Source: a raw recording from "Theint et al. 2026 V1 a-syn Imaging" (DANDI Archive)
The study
Lewy body dementias involve alpha-synuclein aggregates in cortical neurons and impaired visual perception. Thy1-jRGECO1a mice received alpha-synuclein pre-formed fibrils, which seed aggregates, or a control solution in primary visual cortex (V1), and were imaged awake through a cranial window over the following months.

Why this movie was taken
It is one of many recordings, made with gratings or a black screen, to compare activity between groups and over time; it was not chosen for what it shows. Mouse 904, awake and head-fixed, upper layers of V1, 3 months after injection; which injection is not stated. Left: jRGECO1a fluorescence, which brightens when neurons and their processes fire; it does not report aggregates. Right: dF/F of the same field against each pixel's 30th percentile, black 0% to white +96%; faint flickering grain is photon noise. By protocol, gratings drifting in one of 8 directions were shown to the opposite eye for 1 s, with 3 s of gray between; onsets and directions are not in the file. Raw rate 10 Hz, 4 frames averaged: 150 frames, about 0.4 s apart, 0 to 59.6 s, excerpted from a longer recording. Pixels 1.1 µm. Frames were rigidly aligned (shifts up to 10 raw px), smoothed and resized; motion in depth and bleaching are uncorrected. The view may be rotated or mirrored.

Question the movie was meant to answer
Which cells or processes, if any, change fluorescence during grating viewing, when, and is there any repeated or shared timing?

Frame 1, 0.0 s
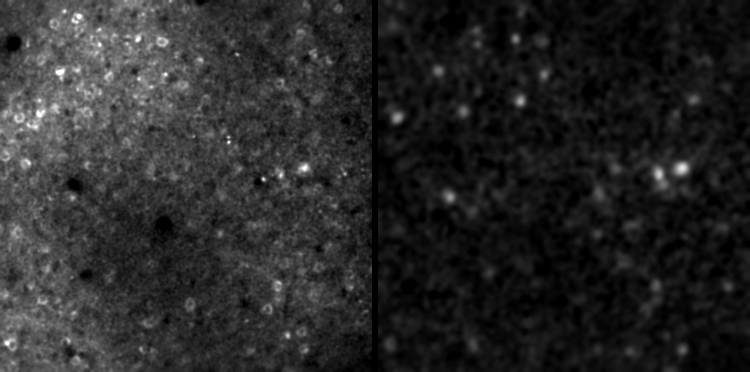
The field holds upper-layer neurons of primary visual cortex, mostly excitatory cells, since Thy1-jRGECO1a lines express mainly in pyramidal neurons (PMC6181368). Many somata appear as rings because jRGECO1a fills the cytoplasm but is largely kept out of the nucleus. The haze between them is neuropil, the mesh of dendrites and axons, and the round dark gaps are probably blood vessels passing through the plane. A few compact, very bright specks may be indicator stored in lysosomes, as reported in these lines (PMC6181368), so resting brightness alone is not activity.

When a neuron spikes, calcium enters through voltage-gated channels, binds the indicator and is cleared. In anaesthetised mice of these lines the signal halves in about 0.11 to 0.18 s (PMC6181368), so closely spaced spikes blur together and a short burst can be mostly gone one frame later. In mouse V1, neighbouring cells often prefer different directions, so each grating should recruit a sparse, intermingled subset. The recording tests who responds, when, and whether cells share timing, in a cortex that may or may not carry seeded alpha-synuclein.

The network is already sparsely active: roughly a dozen soma-sized spots stand above their own baseline, led by two close neighbours, while most cells and the neuropil stay quiet. One frame cannot separate a grating response from spontaneous firing, or a rising transient from a decaying one.

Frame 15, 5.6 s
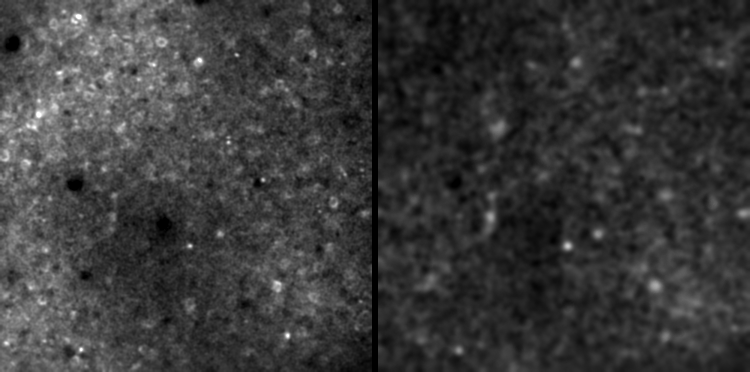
The network's sparse activity passes quickly from one set of cells to another. The two neighbours active at 0 s are back near baseline by 0.8 s, so that frame probably caught their transients late, while other scattered somata have brightened. By 2.0 to 2.8 s most of these have dimmed and the field is nearly quiet, as expected when spiking stops and calcium is pumped out of the cytoplasm.

One soma brightens strongly at 0.8 s, is near baseline by 2.0 s, then brightens again at 4.8 s and is fading at 5.6 s. That 4 s spacing matches the grating cycle, but a single repeat without known onsets could equally be spontaneous bursting. Most of the other cells active at 0.8 s do not return with it.

By 5.6 s the neuropil has brightened broadly, and a thin curved process stands out. This could be shared synaptic and dendritic input, but a small depth shift could also contribute, since one vessel gap darkens and broadens in the same frame.

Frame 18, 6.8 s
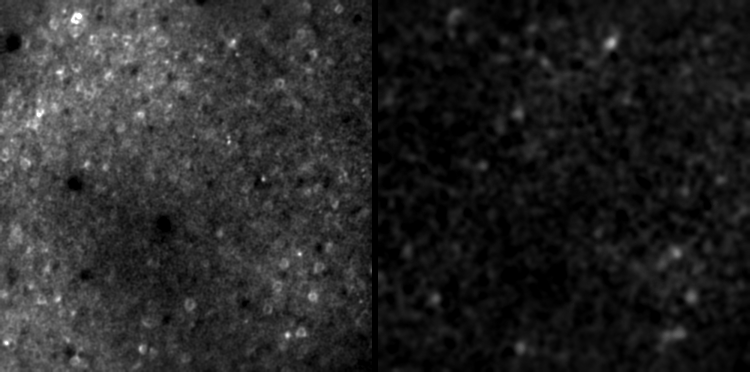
The network's broad neuropil signal falls back by 6.8 s after staying raised through 6.0 and 6.4 s, while single neurons keep firing at different times. The clearest is one soma that is quiet at 5.6 s, reaches the display ceiling at 6.0 s, dips at 6.4 s and is brighter again at 6.8 s. Calcium from one short burst should be mostly cleared within about 0.4 s, so this cell probably keeps spiking or bursts twice. Another soma peaks at 6.4 s and is fading at 6.8 s, so these two did not start together.

Somata look smeared at 6.0 and 6.4 s, and different rings are sharp at 6.8 s than at 5.6 s, so the brain probably moved, perhaps with the mouse. The curved process is lost as the smearing begins, so its disappearance could reflect movement or calcium clearance. Movement and arousal raise V1 activity in other mice, so the neuropil rise could still be partly real, but it cannot be assigned to a grating.

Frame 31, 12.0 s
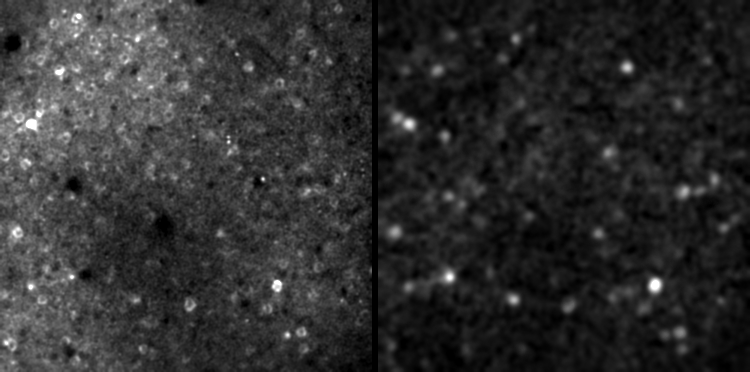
The network now recruits neurons in waves separated by near-silence, the clearest sign so far of shared timing. A small group bursts at 7.2 s, one soma past the display ceiling, and only two or three stand out at 7.6 s. About sixteen somata are up at 8.4 s, activity thins by 9.6 s and almost stops at 10.0 s, and a larger group starts at 10.8 s, reaching about twenty by 11.6 to 12.0 s. With the earlier activity near 0.8 and 4.8 s and the quiet near 2 s, this fits the 4 s grating cycle.

Membership partly changes, as expected if successive gratings drive cells with different direction preferences, but at least five somata join both waves. One is bright at 8.4 s and again at 12.0 s, and another is weak at 8.4 s but very bright at 11.2 s and largely faded by 12.0 s. They may be broadly tuned or spontaneously active.

Peaks are staggered within a wave: one soma, already active at 6.8 s, fires from 8.4 s and is strongest at 9.6 s as the others fade. A patch of neighbouring somata brightens together at 10.8 to 11.2 s and partly fades by 12.0 s, suggesting brief shared input, though a depth shift could contribute.

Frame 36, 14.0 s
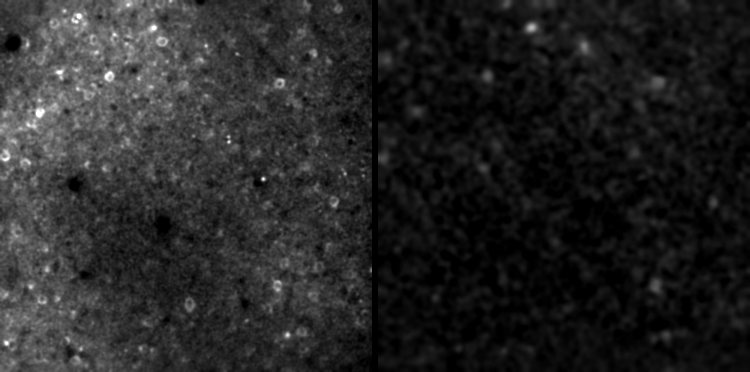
The network comes down from the shared wave within about 0.8 s: about half the somata active at 12.0 s have dropped out by 12.8 s, probably because they stop firing and clear their calcium. By 14.0 s the field is nearly silent, with only a few weak somata. Quiet near 2, 10 and now 14 s is consistent with the 4 s grating cycle, though without onsets this remains a correlation.

One soma behaves differently. It stays at or near the display ceiling from 12.0 through 13.6 s, then fades to a faint signal by 14.0 s. The indicator alone cannot hold a signal that long after a short burst, so the cell probably keeps spiking, either through a longer response or spontaneous bursting.

A few cells join late: one soma is quiet at 12.8 s, jumps at 13.2 s and is mostly gone by 13.6 s, while a small cluster elsewhere lights at 13.2 s and fades by 14.0 s. Their timing may be spontaneous. Some rings are sharper at 14.0 s with little dF/F signal, so a slight depth shift could hasten some of the apparent fading.

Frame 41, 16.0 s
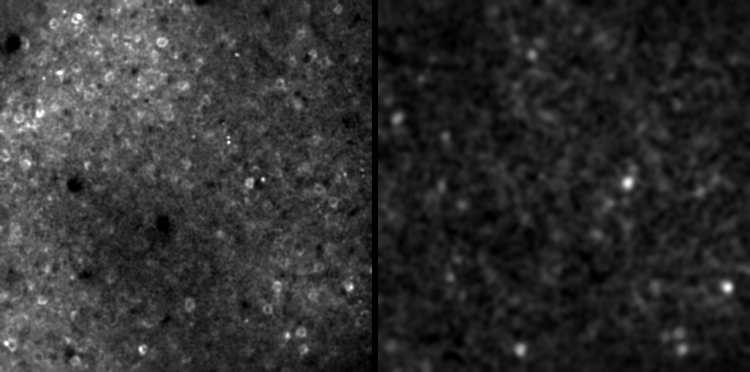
The network leaves its silence at 14.4 s through a few strong bursts, and a different set of neurons then becomes active by 16.0 s. At 14.8 s one soma jumps past the display ceiling while two others rise with it, one near a vessel gap. The brightest is dimmer at 15.2 s and still raised at 15.6 s, slower than one short burst would clear, so some spiking probably continues. Its ring is sharp both before and after, so movement in depth is unlikely to explain this transient.

By 16.0 s a soma beside another vessel and several others are up, with a modest rise in neuropil. One soma fires at 15.2 s, dips at 15.6 s and rises again, suggesting separate bursts. Some different rings are in focus, so part of the neuropil change may be a depth shift.

The timing favours the grating cycle. Recruitment out of silence began at 10.8 s and again at 14.8 s, and the silences bottomed at 10.0 and 14.4 s, both close to 4 s apart. A shared input could pace the network this way, but without known onsets spontaneous firing is not excluded.

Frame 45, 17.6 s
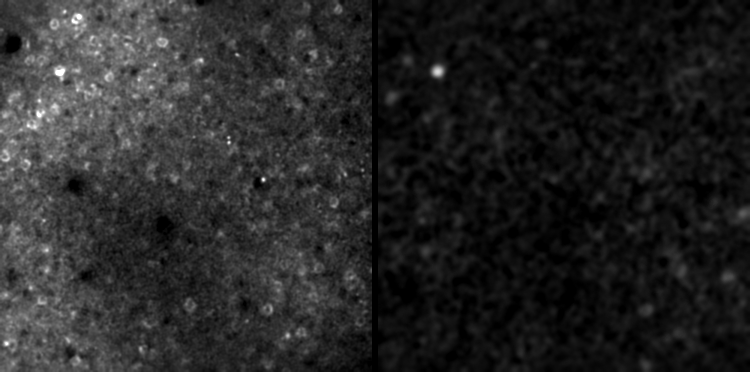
The network passes its activity between neurons within about a second, then falls nearly silent by 17.6 s except for one soma. The soma beside the vessel stays bright through 16.4 s and is nearly gone by 16.8 s, when several somata near it are up, one with a thin process. This looks like a handover between cells. Such a drop fits the indicator's fast decay once spiking stops, although the vessel-side ring also fades from the resting image, so some loss may be a depth shift.

The surviving soma rises at 16.8 s, passes the display ceiling at 17.2 s and is dimmer at 17.6 s. Its brightening over two frames suggests repeated spikes adding calcium faster than it is cleared. Two neighbours brighten with it at 16.8 s but fade by 17.2 s, so they share a start, not a duration.

Lulls at 10.0, 14.4 and 17.6 s average about 4 s apart, as do the starts at 10.8 and 14.8 s. That matches the grating cycle, but without known onsets it cannot establish visual drive.

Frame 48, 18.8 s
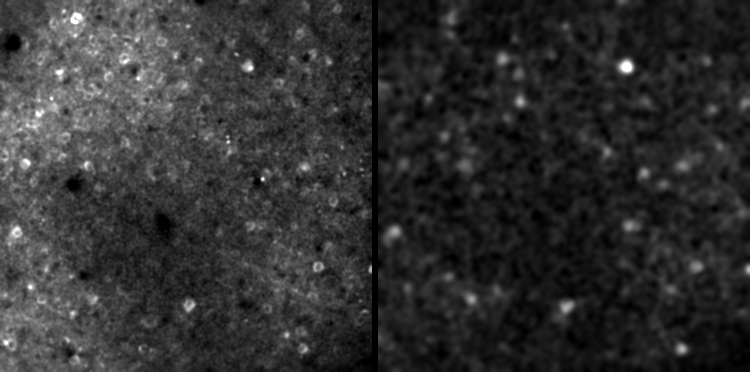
The network sinks further into its lull at 18.0 s, then recruits a new, larger set of neurons by 18.8 s. The last soma of the previous wave fades strongly within 0.4 s, as expected when spiking stops and calcium is cleared. A few cells lead: one is faint at 18.0 s, brightens by 18.4 s and is nearly back to baseline by 18.8 s, though its ring stays in focus, so this looks like a brief burst. Then about twenty scattered somata are up, one past the display ceiling.

Part of this wave may not be firing. Several rings are newly sharp and a vessel gap has changed shape, suggesting a depth shift, and the brightest soma had no clear ring beforehand. Another soma brightens where its ring was already visible, better evidence for activity.

Large recruitments have now begun near 10.8, 14.8 and 18.8 s, 4 s apart each time. That strengthens the match to the grating cycle without establishing visual drive.

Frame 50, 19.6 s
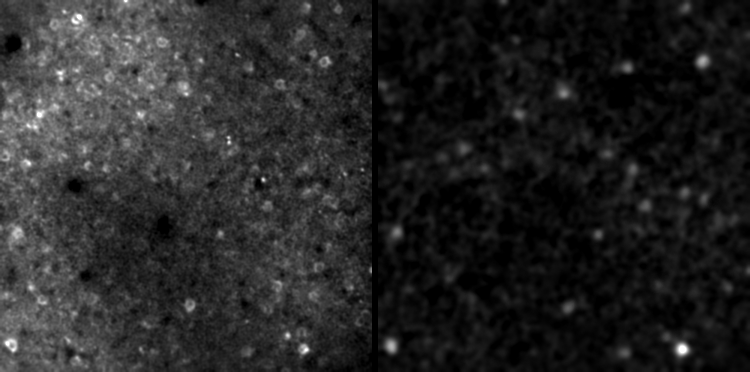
The network moves from broad recruitment to sparse firing: most of the somata that rose together by 18.8 s have faded by 19.6 s, and the neuropil is darker too. Its members follow different time courses. A soma near one edge of the field is moderately active at 18.8 s, passes the display ceiling at 19.2 s and is dim by 19.6 s. A second soma, near a corner, jumps at 19.2 s and is partly faded at 19.6 s. Both had visible rings beforehand, so short spike bursts followed by calcium clearance are likely. A third stays moderately bright, then brightens further at 19.6 s, suggesting renewed spiking as its neighbours quiet.

The brightest soma at 18.8 s dims sharply by 19.6 s and again lacks a clear ring, so movement in depth could still explain part of its transient. Another soma appears at 19.6 s as its ring sharpens, equally ambiguous. Staggered peaks within one wave favour shared recruitment over strict synchrony, whether visual or spontaneous.

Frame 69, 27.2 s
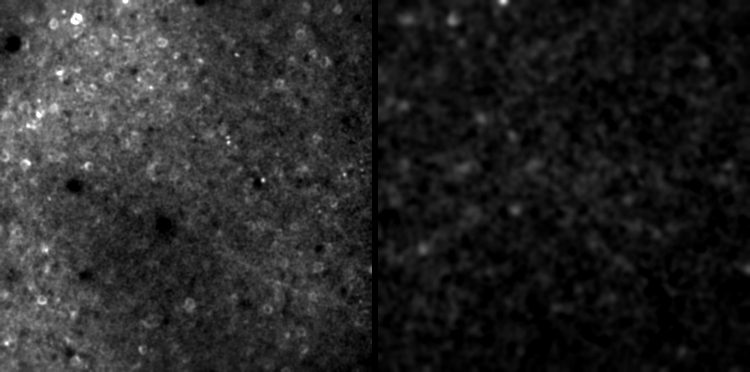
The network surges once more at 20.4 s, then enters its longest silence so far, from 20.8 to 22.8 s, before a new wave begins. About twenty somata are up at 20.4 s, two or three past the display ceiling. One frame later neuropil across the whole field has dropped by about a seventh and most somata are dark. Many rings stay sharp through the silence, so loss of shared input is more likely than loss of the plane, although a field-wide depth change cannot be excluded.

A few cells return at 23.2 s, about seventeen are up at 24.8 s, and activity nearly stops at 25.6 s. Both this start and the silences are close to 4 s after their predecessors. One soma takes part in both waves: strong at 20.4 s, silent at 22.0 s, bright again at 24.8 s and dim by 25.6 s. Successive directions should differ, so it may be broadly tuned or bursting spontaneously. Two others are up at 19.6 s and again near 24.4 to 24.8 s, a looser spacing.

A close neighbour of the recurring soma is weaker at 24.8 s but still active at 26.0 s, so adjacent cells have different response durations. By 27.2 s few somata are active. The mild neuropil rise coincides with lost rings and a newly visible thin process, so a depth shift probably contributes.

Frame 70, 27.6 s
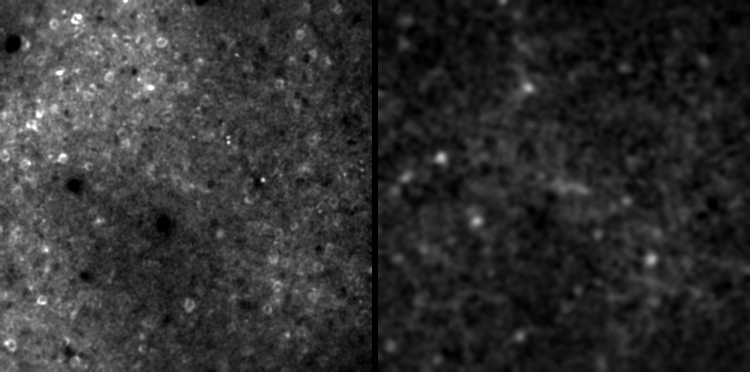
The network swaps one small set of active somata for another within 0.4 s, while the neuropil brightens slightly across much of the field. The few somata active at 27.2 s fade to near baseline, and about half a dozen scattered others rise, none of them reaching the display ceiling.

Calcium can enter this fast during a spike burst, but movement in depth is a strong alternative. Several of the newly bright somata had little or no visible ring at 27.2 s, while other rings lose definition. One soma is better evidence of firing, because a compact bright spot was already there before it brightened.

The thin process noted at 27.2 s fades, and a short, curved segment, probably dendrite, appears elsewhere. Calcium could fill a dendrite during input or back-propagating spikes, but one process replacing another is also what a shifted plane would give. This frame therefore adds little to the case for a grating-locked wave.

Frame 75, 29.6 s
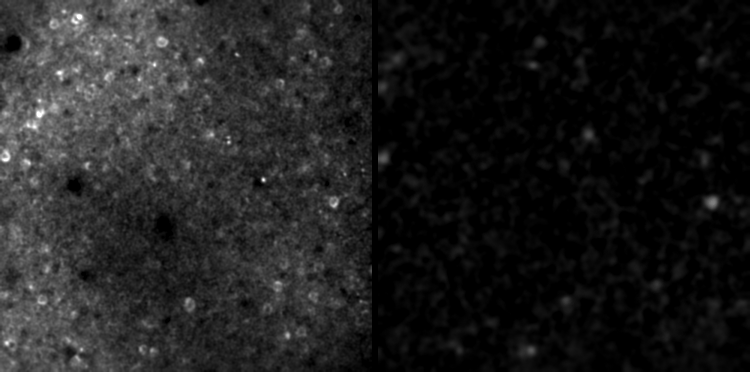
The network passes firing through successive small groups of neurons, then falls almost silent by 29.6 s. Two somata peak near 28.4 s and are much dimmer by 28.8 s. One had been rising since 28.0 s and the other appeared in a single step, so their spike bursts probably started separately. A third soma stays active from 28.4 to 29.2 s, and a fourth brightens at 28.8 s in a ring visible well before and after, making real firing likely.

By 29.6 s only one soma stands out clearly. Its ring was already visible and it was faint at 29.2 s, so it is probably starting a late burst. The same cell was one of the few active at 18.4 s, as the previous waves had died away.

The neuropil also darkens broadly within the last 0.4 s, consistent with less shared input. Many rings remain in view, so movement in depth may exaggerate the drop but need not cause it. This lull begins 4 s after the one at 25.6 s, another match to the grating cycle but not proof of visual drive.

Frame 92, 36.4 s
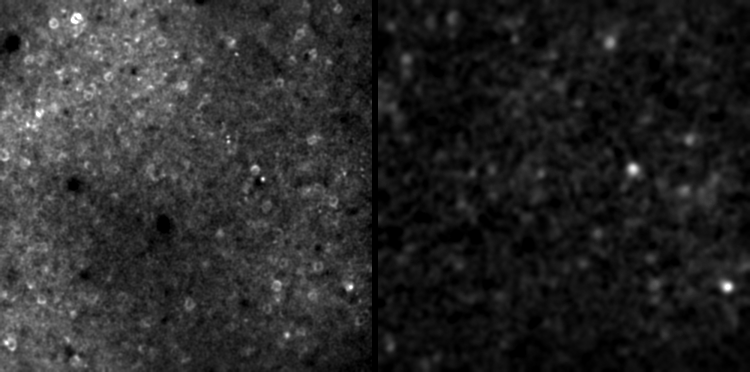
The network deepens its lull until 31.2 s, when nearly the whole field lies below baseline, then goes through two weaker activity episodes, at 32.0 to 33.2 s and at 35.6 to 36.4 s, with several of the same cells in both. The first is broken: neuropil and about eight somata brighten at 32.0 s, everything is dark at 32.4 s, and a few cells return by 32.8 to 33.2 s. Silence follows from 33.6 to 34.8 s. The episodes and the silences are each about 4 s apart, so the rhythm persists although fewer cells join.

At 36.4 s a soma beside a vessel, only weakly raised at 32.0 s, becomes one of the two brightest, and at least two nearby somata reappear at moderate strength. A shared input could re-recruit this group. The resting image away from active cells is also somewhat alike at 32.0 and 36.4 s, so the brain may have returned to a similar depth.

A soma near the field's edge is strong at 32.8 s under much darker neuropil, silent at 34.0 s, weak at 35.2 s and strong again at 36.4 s. Its 3.6 s return is compatible with the grating cycle or spontaneous bursting, but it has little visible ring when quiet.

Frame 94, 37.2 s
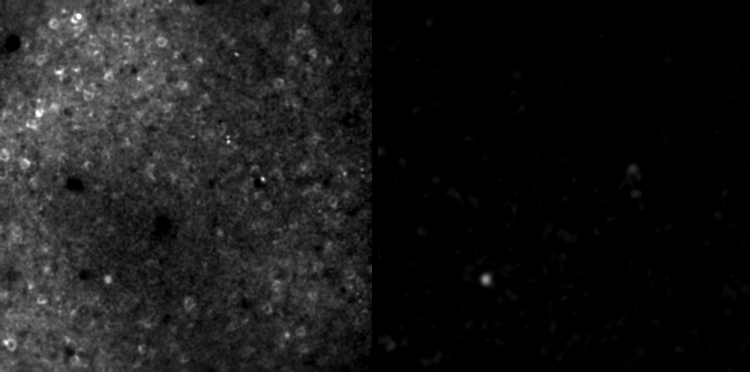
The network's second episode collapses within 0.8 s, and firing narrows to almost a single soma. The vessel-side soma dims sharply by 36.8 s but keeps a faint signal at 37.2 s, as expected if spiking stops and calcium clears. At 36.8 s two more spots beside it and a small group nearby are moderately raised, then also fade. They could be neighbours recruited late, but those hugging the vessel might also come from a shift of its edge.

The edge soma goes from the display ceiling to about a fifth of that in 0.4 s. A half-decay near 0.17 s would produce this, within the 0.11 to 0.18 s reported for Thy1-jRGECO1a mice (PMC6181368), so the end of a burst explains the drop. Its ring is hard to see when it is quiet, so a depth change cannot be ruled out from its shape.

By 37.2 s the neuropil is also dark almost everywhere, while many rings stay visible, so shared input probably falls. One bright soma appears in a single step, as a short burst could. This lull begins 3.6 s after the one at 33.6 s, close to the 4 s cycle.

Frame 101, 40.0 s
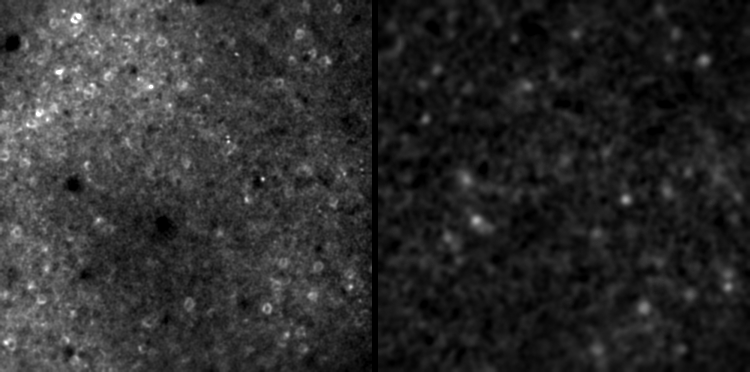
The network stays almost silent from 37.2 to 39.2 s, then brightens broadly in neuropil and about a dozen scattered somata by 40.0 s. The lone soma of 37.2 s fades within 0.4 s, which the indicator's fast decay after a short burst would produce. A few somata rise weakly at 38.0 s and fade by 38.4 s, too few to count as a wave.

At 39.2 s even the background grain disappears, meaning nearly every pixel is below its baseline. The resting image still matches its average about as well as usual, so reduced shared input is more likely than a large move out of plane. One soma gives good evidence of firing: its ring is visible throughout, and it brightens by 39.6 s and stays up at 40.0 s.

Recruitment began near 27.6, 32.0, 35.6 and now 39.6 s, close to the 4 s grating cycle. The image away from active cells is also unusually similar at 36.4 and 40.0 s, so the brain may return to one depth as part of this rhythm, perhaps because the mouse moves with it. Grating drive and time-locked movement are therefore both possible.

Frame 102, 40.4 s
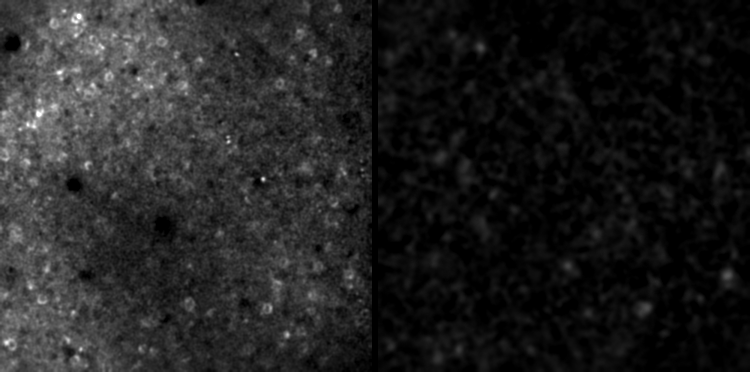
The network's recruitment pauses within 0.4 s: most of the dozen somata up at 40.0 s return to near baseline and the neuropil goes dark with them. The brightest keep about a fifth to a third of their signal, the fall expected one frame after spiking stops given a half-decay of 0.11 to 0.18 s in Thy1-jRGECO1a mice (PMC6181368). Some of these somata are barely visible at rest, so a depth shift could add to their loss, but it is not needed to explain the speed.

One soma is better evidence of real firing. Its ring stays visible while its signal dims but persists at more than half its earlier level, so it may have fired longer than its neighbours. Near the field's edge, one of two adjacent spots fades as the other brightens and its ring sharpens, which looks more like a changed plane than one cell handing over to another.

The central vessel gap stays roughly round through this loss, so its shape is a weak guide to depth.

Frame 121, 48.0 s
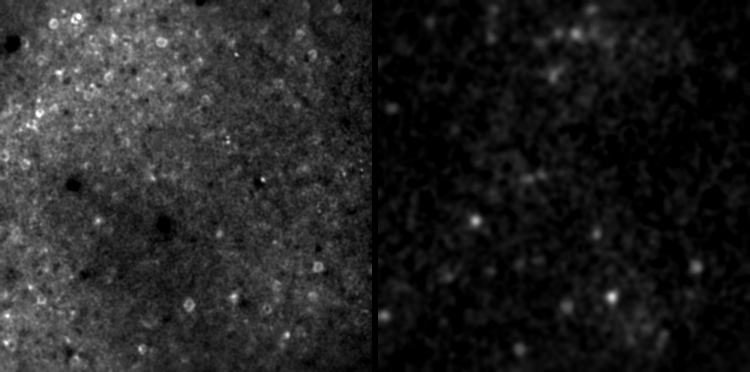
The network fires again at 40.8 to 41.2 s, falls quiet until 42.8 s, and then recruits two further groups. At 40.8 s about eight somata are up, the strongest passing the display ceiling, and another bursts at 41.2 s. Background grain is largely lost from 41.6 to 42.8 s although many rings stay visible, so reduced shared input is plausible.

From 43.2 to 44.0 s about eleven somata and the neuropil brighten, and a thin process, probably dendrite, lights beside one of them. Silence returns at 44.4 to 45.2 s, a few cells stir at 45.6 s, and at 46.8 s several burst past the ceiling. Three of these have rings visible when quiet, and by 47.2 s all have dropped to about a third or less, supporting spike bursts followed by calcium clearance. One of them was also active at 44.0 s, a return in 2.8 s.

By 48.0 s mostly different somata are active, and the brightest had little ring beforehand. Recruitment near 39.6, 43.2 and 46.8 s keeps roughly to the 4 s grating cycle, although the silence at 44.4 s comes early. The turnover fits changing visual drive or spontaneous firing.

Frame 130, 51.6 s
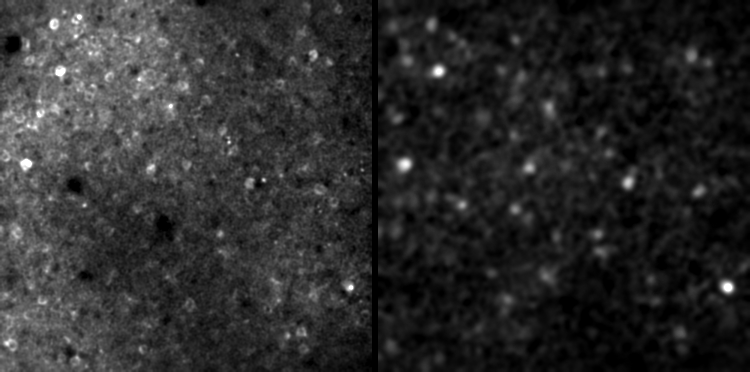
The network falls almost silent by 49.6 to 50.4 s, then recruits a broad new wave of neurons by 51.6 s. Before the lull, a soma near the field's edge bursts past the display ceiling at 48.8 s and is dim by 49.2 s, as expected of a short spike burst followed by calcium clearance. At 49.6 and 50.4 s most of the field is below baseline although many rings stay in view, so shared input probably falls, without excluding a slight depth shift. One soma still lights at 50.4 s with short processes, probably dendrites. It peaks at 50.8 s and is dim by 51.2 s, so it leads the wave rather than joining it.

In the new wave, about a dozen somata are up from 50.8 s and twenty by 51.6 s. One brightens at 51.2 s and passes the ceiling at 51.6 s from a ring already visible, suggesting continued spiking, while a corner soma peaks at 51.2 s and has faded by 51.6 s. Two others, one beside a vessel, lacked clear rings and are ambiguous.

This wave starts at 50.8 s, 4 s after the bursts at 46.8 s and about 8 s after the start at 43.2 s, so all three fit the grating cycle.

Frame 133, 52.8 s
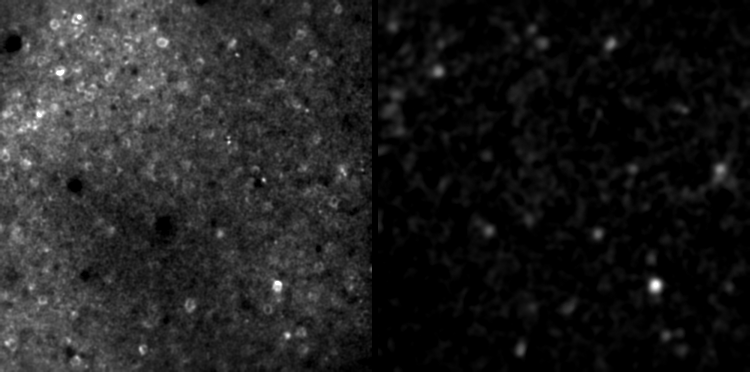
The network's broad wave breaks up quickly, and firing passes through small groups until the neuropil also goes dark by 52.8 s. By 52.0 s many of the wave's somata have dimmed while one near the field's edge passes the display ceiling. Its signal more than halves by 52.4 s and is near baseline by 52.8 s while its ring remains, the decline expected as a spike burst ends and calcium clears. Another soma peaks near the top of the field at 52.4 s and is weak at 52.8 s with its ring still sharp, also supporting a short burst.

The strongest neuron shows a thin process, probably dendrite, at 52.0 s, when its soma is already moderately raised. The soma passes the ceiling at 52.4 s and stays bright at 52.8 s as the process vanishes. Its ring was in view at 51.2 and 52.0 s, so the plane did not simply move from dendrite to cell body. Dendritic input followed by stronger somatic spiking is plausible, with a small tilt or depth change helping to hide the process.

One soma of the earlier wave dims, then brightens again at 52.8 s, suggesting renewed spiking or a return to focus. The neuropil's loss may likewise mix reduced input with movement.

